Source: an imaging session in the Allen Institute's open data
# Unearned water and the neighbours of a neuron that did not learn

A mouse was meant to earn water by firing one neuron in its motor cortex. It was rewarded on 89 of 121 trials, which looks like success. But the microscope's light detector had a wandering baseline, and on 27 of those trials the water arrived with no detectable help from the neuron. The neuron showed no reliable sign of learning.

The accident gave the surrounding circuit a set of conditions that nobody had planned: rewards that were earned, rewards that crept in by themselves, and two minutes with none. Through all of them, two tightly coordinated groups of cells dominated the recorded population. One rose with licking and other signs of movement as the water approached. The other fired in joint bursts, during which three neighbours dropped. Both went quiet during the longest wait for water, when the mouse seems to have gone still. Later, light pulses meant to probe the circuit left five of twenty cells with calcium that stayed high.

## The circuit and the experiment

The cells lay 120 µm deep in primary motor cortex, around the top of layer 2/3, in an eight-month-old female mouse. At this depth, excitatory pyramidal cells mix with several kinds of inhibitory interneuron. The mouse carried a light-gated channel, ChRmine, and a calcium indicator in neurons with a history of expressing the glutamate transporter VGLUT2. A virus supplied a second indicator, jGCaMP8s, under a promoter active in both excitatory and inhibitory neurons. The genotype therefore does not identify the recorded cells.

Twenty-nine hand-picked cells were imaged 58 times a second, for about four minutes of rest and 21 minutes of task. On each trial a tone sounded, and a water port stepped toward the mouth whenever one "conditioned" neuron's brightness passed a threshold. If the port covered 6 mm within ten seconds, a lick released water. In other mice on this task, the conditioned neuron raises its activity within tens of trials, more than its neighbours do (Daie and colleagues, 2026 preprint, PMC12991118).

The experimenter marked this session "Do not analyze!" because of the detector fault. The fault added nearly the same amount to every cell, so the baselines of rarely active cells reveal it and it can be subtracted. That rescues brief events and relations between cells, though slow changes remain less certain. Activity is given in standard deviations (SD) of each cell's own signal during the task. Everything measured here comes from one session in one mouse.

## The conditioned neuron had only partial control and did not improve

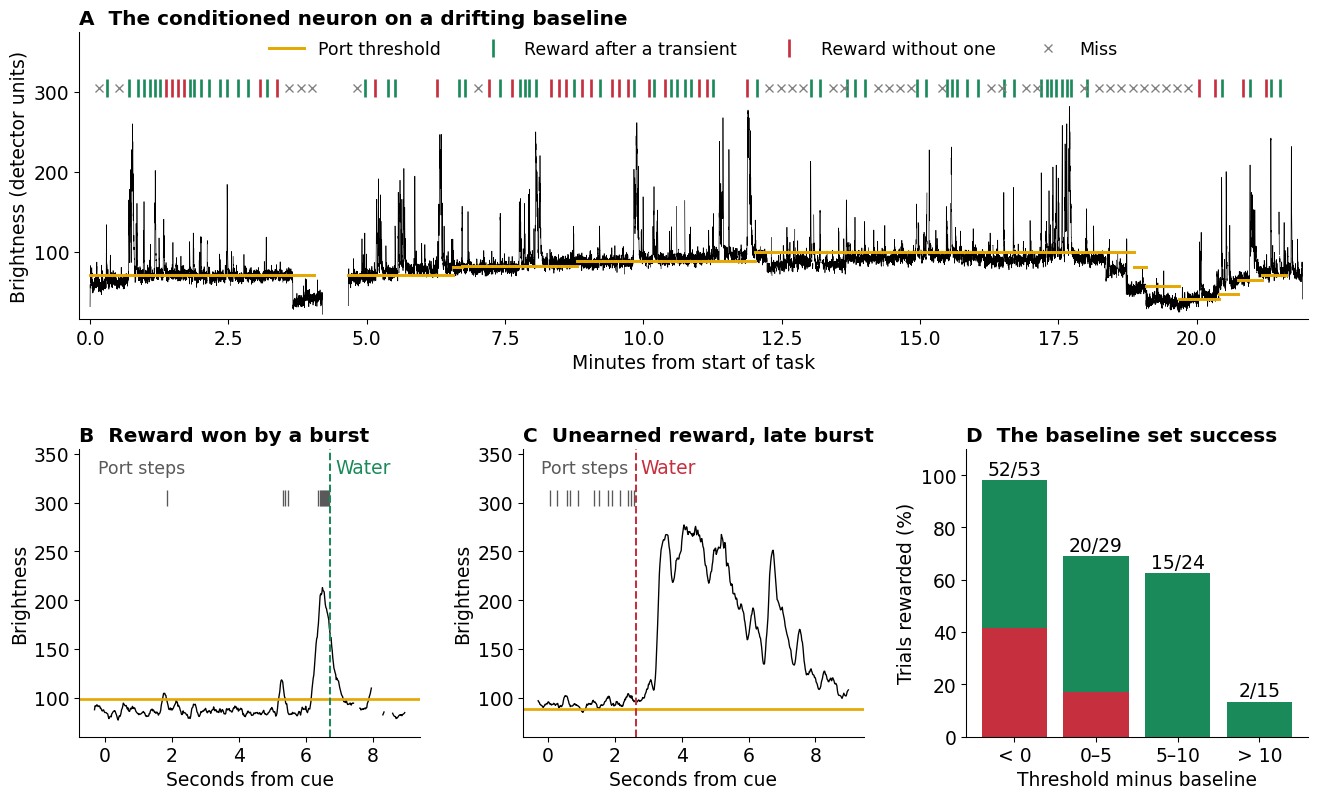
The conditioned neuron was silent most of the time. Now and then it produced a calcium transient, the mark of a burst of spikes. It was connected to the port as intended: its signal peaked 30 to 40 ms before the port's steps. But the detector's baseline wandered over 67 brightness units, more than the neuron's median transient of 51, and the threshold was reset ten times along the way.

When the baseline sat above threshold, 52 of 53 trials were rewarded. When it sat more than ten units below, 2 of 15 were. About half of the port's steps on rewarded trials occurred outside any transient. On 27 rewarded trials the neuron never rose four times its baseline noise between the tone and the port's arrival. Looser or stricter criteria give 13 to 33 such trials, and isolated spikes could have gone unseen. On 44 other trials, transients drove most of the steps.

Across the four quarters of the task, the neuron was active for 3.7, 3.6, 3.9 and 4.7% of the time in which it could move the port. Its trial-by-trial activity had no reliable trend (p = 0.15). Over the whole task, pauses included, it was active 9% of the time, against 14% at rest.

Most of its output was also wasted, since 82% of its transient signal came after the port had arrived. This can look like a response to reward, as in panel C. Yet after unearned rewards the neuron was not reliably more active than at randomly shifted times. The task rules can account for the pattern: the start of a long burst finishes the trial, and the next trial waits until the burst is over.

A plausible reason for the lack of learning is that silence often paid as well as firing did, leaving reward little to select. One session cannot prove this, because a neuron might also fail to improve with working equipment.

## Twelve neighbours formed two groups that existed before the task began

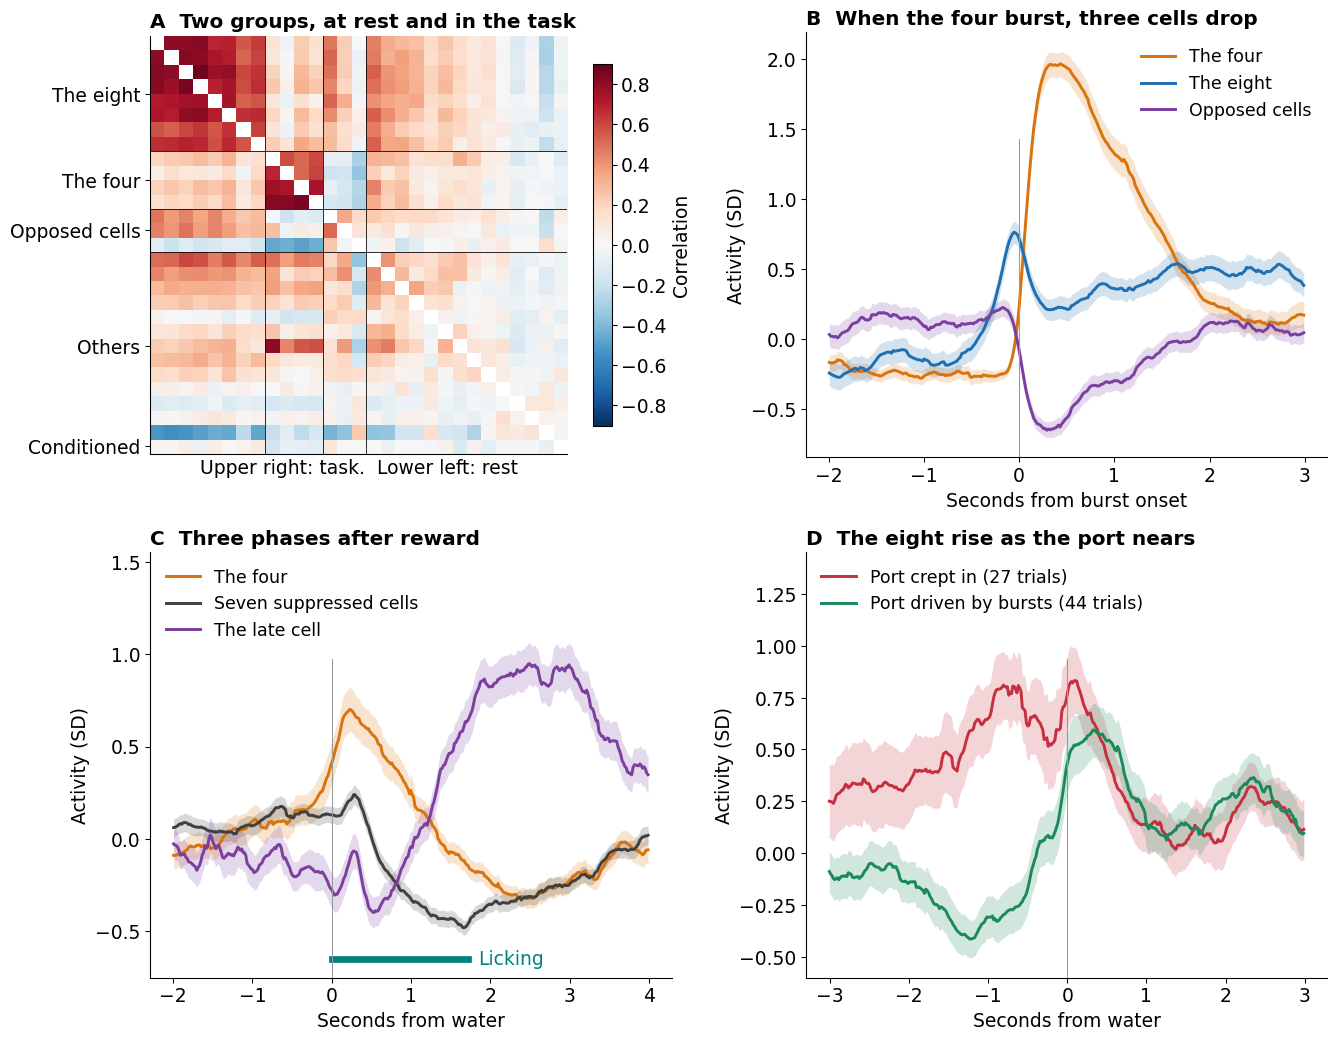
Eight cells rose and fell together almost continuously. Their mean pairwise correlation was 0.69, on a scale where 1 means identical time courses. Four other cells stayed low and then burst together for a second or two, with a mean correlation of 0.59. Call them the eight and the four. The correlation between the groups was only 0.15, and among the remaining 17 cells it averaged 0.04. The conditioned neuron stood apart from both, at −0.04 with the eight and −0.07 with the four.

The groups were defined from task activity, but they were already present in the preceding rest, with internal correlations of 0.70 and 0.78. Across all pairs of cells, the pattern at rest matched the pattern in the task at 0.90. The task changed how much these cells were used while leaving their partnerships largely intact. The four, for example, burst 4.4 times a minute in the task and 1.7 times at rest.

The members were not one cell counted several times, because their frame-to-frame noise was essentially independent. Shared background light and measured brain movement explained little of their coordination: without these, the correlations were still 0.63 and 0.55. Both groups did tend to be active when the brain shifted in depth, with correlations of about 0.5 for the eight and 0.3 for the four, so body movement is a likely companion of their activity.

In visual cortex, parvalbumin interneurons are spontaneously active and highly synchronised, and interneurons containing the peptide VIP are also more synchronised than pyramidal cells (Nature Communications, 2019, PMC6557841). A reasonable guess is that the eight are parvalbumin cells, each pooling input from much the same local population. No marker confirms this. The cells were also chosen by hand, so eight in 29 says nothing about how common they are.

## When the four burst, three other cells dropped

The four produced 90 distinct joint bursts during the task. Within 0.6 s of burst onset, three otherwise busy cells each fell about 0.6 SD below their usual level (p < 0.001 against shifted times). Each was below its average on 80 to 88% of bursts, against about 54% of random moments. The drop was just as deep in the 29 bursts with no lick contact nearby, so it did not depend on drinking. All three also fell during the six bursts at rest.

The events had an order. The eight rose first, by 0.57 SD in the quarter second before onset. They then fell back as the four climbed and the three opposed cells sank.

A shift of focus could brighten some cells and dim others, and movement was sampled too slowly to exclude that fully. Two observations favour real suppression. The opposed cells lost 15 to 22 brightness units, while rarely active cells typically changed by about three or less. And the drop was just as deep in the half of bursts with the smallest measured shift in depth.

VIP interneurons are known to inhibit somatostatin-containing Martinotti cells, which in turn inhibit pyramidal dendrites (Nature Communications, 2016, PMC5141346). Most VIP cells across cortex also respond to reward or punishment, and their activity follows arousal and movement (Szadai and colleagues, 2022, PMC9683790). The four could be VIP cells and the opposed cells their targets. That is a guess from timing, and a shared input with opposite effects would look the same. If these bursts did release pyramidal cells from inhibition, the conditioned neuron did not benefit. It was slightly less active during them.

## Reward brought excitation, then suppression, then one late cell

The tone, which sounded as the port withdrew, was a weak stimulus here, raising responsive cells by only about 0.25 SD. No cell changed reliably when a failed trial timed out. The arrival of port and water was far more effective. In the first 0.6 s after water, 19 of the conditioned neuron's 28 neighbours rose and one fell. The eight peaked at about 0.1 s and the four at about 0.2 s. Both were rising before the water came, so the port's approach or the start of licking must contribute.

Licking without water also excited both groups. In 57 such bouts, most of them brief, the eight rose 0.40 SD, close to the 0.51 SD with water. The four rose only 0.23 SD, against 0.62 with water, but the shortfall came from bouts of one or two licks. With three or more dry licks they rose about 0.5 SD. The four also burst at only about a third of rewards, and three-quarters of their bursts began more than a second from any reward. Both groups therefore seem tied to the action more than to the water itself.

Between 1.2 and 2.5 s after water, the balance reversed. Seven cells were suppressed by 0.28 to 0.65 SD, and only four were elevated. The strongest of these was one of the three opposed cells. It reached half height at 1.3 s and peaked near 2.5 s, rising by 0.88 SD after water and by 0.02 SD after dry licking.

This late cell came on at about the time drinking ended, but it did not track the last lick. In short, medium and long drinking bouts, licking stopped at 1.4, 1.7 and 2.1 s, while the cell reached half height at 1.4, 1.3 and 1.3 s. Nor was it simply rebounding from suppression, since it did not overshoot after bursts of the four away from licking. It may follow a later part of consumption, such as swallowing, which was not measured.

The late cell and the four kept their timing through the session. The average time courses of their reward responses correlated between the first and second half of the rewards at 0.93 and at 0.82 to 0.87. The median for all cells was 0.63, and the eight were less consistent, ranging from about zero to 0.68.

## The eight rose as the port approached, probably because the mouse moved

Earned and unearned rewards arrived differently. When bursts drove the port, it covered roughly the last half of its path in a median of 0.27 s. When the baseline drove it, the same stretch took 2.1 s. The mouse responded to the slow approach. It licked the port early on 14 of 27 creeping trials, but on only 4 of 44 burst-driven trials.

The eight reflected this difference. From 2 to 0.5 s before water, they stood 0.55 SD above their mean when the port crept in and 0.27 SD below it when a burst drove it (p < 0.001). The gap held in trials without early lick contacts, but shrank from about 1.0 SD in the first half of the trials to an uncertain 0.35 SD in the second. More generally, their activity grew by about 0.15 SD for each millimetre the port advanced (95% interval 0.05 to 0.27), and did not grow with elapsed time alone. The eight were not moving the port by leaking light into the conditioned neuron's signal, which was unrelated to them when that neuron was silent.

The brain also shifted in depth as the port neared, a sign that the mouse was moving. Allowing for this shift halved the gap between the two kinds of trial and cut the growth to 0.04 SD per millimetre or less. A change of focus is unlikely to be the whole cause, because a slow drift in depth of similar size barely changed the eight. Their likely drive is the mouse's own movement as it gets ready to drink, though expectation of water cannot be separated from that.

Once water came, the two kinds of trial were indistinguishable. The eight reached 0.55 SD after earned rewards and 0.64 after unearned ones, and the four reached 0.57 and 0.69. Neither group showed a sign of marking whether the neuron had done the work.

## During the longest wait for water, the circuit switched to a state resembling rest

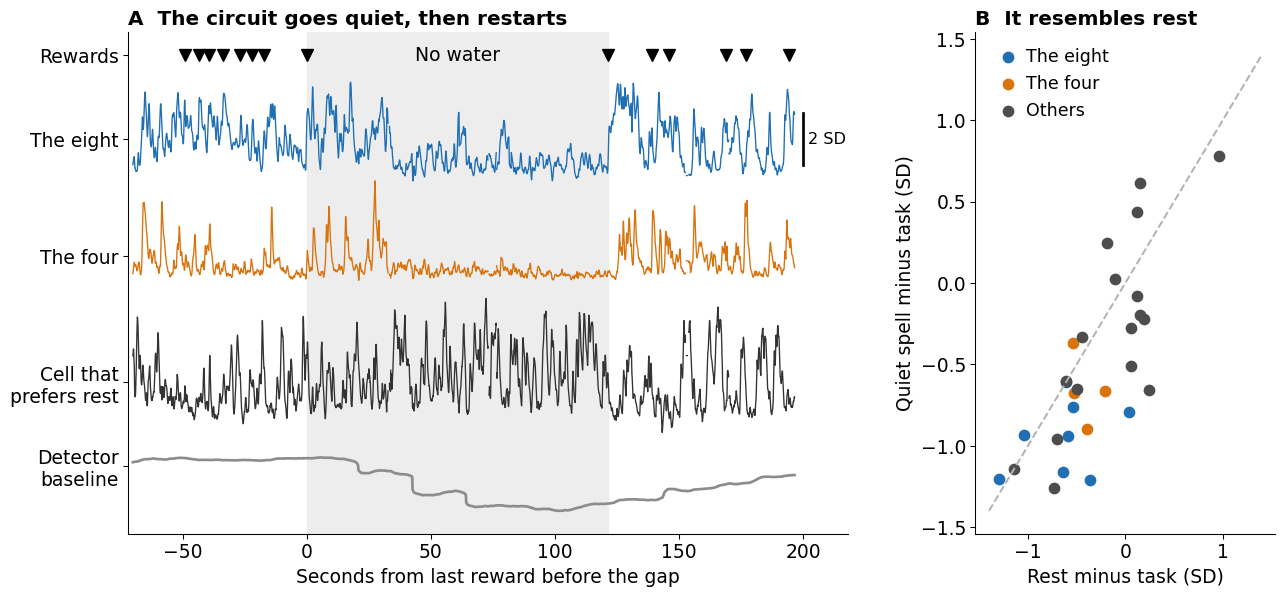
Near the end of the task the detector baseline fell, prolonging a run of nine misses. No water came for 122 s. For the first 34 s the circuit carried on. Then it changed abruptly and stayed changed for 87 s, through seven more tones.

The eight dropped 0.95 SD below their earlier task level, about twice as far as in any equally long earlier stretch. The four produced no bursts, where their earlier rate predicted about seven. Twenty of 29 cells fell by more than 0.3 SD and three rose. The largest rise, 0.78 SD, belonged to the cell that had most preferred rest before the task. Across cells, the changes matched those seen at rest with a correlation of 0.76. No earlier stretch exceeded 0.56.

The detector is an obvious suspect, but several things argue against it. Fast fluctuations, which an added baseline cannot shrink, fell to 61% of their earlier size in the eight and 25% in the four. In the rest-preferring cell they grew by 27%. And the quiet ended while the baseline was still low: the eight jumped about 1.5 SD within half a second of the next reward.

The mouse had probably gone still, withdrawing the movement and arousal signals that feed these cells. The brain's shifts in depth fell to about a third of their earlier size over the same 87 s. Lack of water need not be the cause, since this happened only once and three earlier waits of 56 to 81 s produced no such drop.

The restart fits this reading. The port crept all the way in while the eight stayed about 1 SD below their mean, so its approach alone did not drive them. They jumped only when the mouse licked. The four stayed quiet for about four seconds more, despite the water, and resumed as the brain began to move again.

## Repeated light pulses left five cells with persistently high calcium

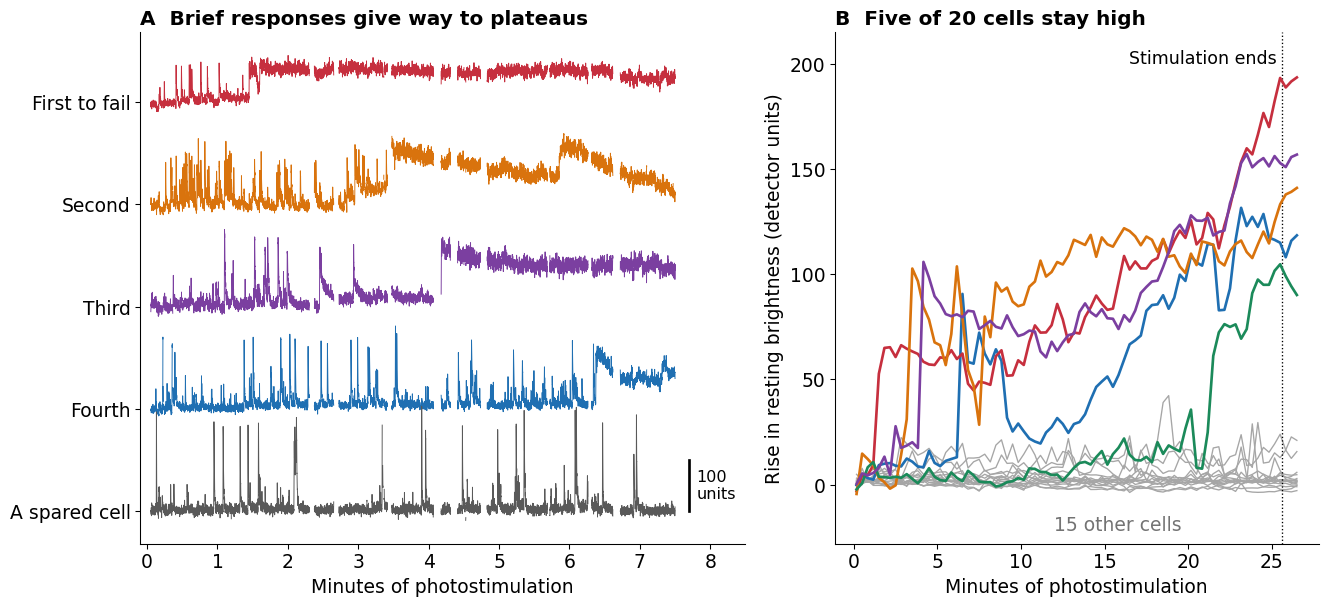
After the task, a set of 20 cells that included the conditioned neuron was imaged while a second laser delivered 1,377 brief stimuli at four powers, about one every 1.1 s. Detector dropouts hid about a quarter of this recording. The record of which target and power came when is missing, so connections between cells cannot be mapped. The rhythm is nevertheless plain in the cells. Nineteen of 20 had transients locked to it, typically decaying by half in 0.23 s.

Five cells then stopped recovering. At 1.5, 3.5, 4.2, 6.4 and 21.2 minutes, one after another jumped to a plateau of high fluorescence. Four of these jumps fell within 60 ms of the stimulation beat, and the other was hidden by a dropout. The first cell failed after only ten detected responses. The second had been unusually sensitive, responding to 35 of the first 121 or so stimuli, when a typical cell responded to five or six.

Two of the five partly recovered and then rose again. All five ended 93 to 193 units above their starting brightness and remained high through the final minute or so, after stimulation had apparently ceased. The other 15 ended between 3 units below and 21 above. Separate onsets in separate cells rule out the shared detector baseline.

All five were among the nine initially brightest cells, but the link to brightness is only suggestive (p = 0.07 by rank). The conditioned neuron, as bright as any, was spared and is the bottom trace in panel A. One dim cell also changed for good at about 2.5 minutes, fluctuating thereafter around a level 12 units higher, a third of the height of its earlier transients.

The likeliest explanation is injury, with calcium entering faster than the cell can remove it. The affected cells may carry more ChRmine, or may simply sit closer to the focus of the laser. Ultrafast laser light can also open calcium channels without any added light-gated protein (Cheng and colleagues, 2021, PMC8249419), so the channel need not be the cause. Whether these cells died is unknown. By the end of the recording, at least a quarter of the probed cells were no longer in the state the probe was meant to measure.

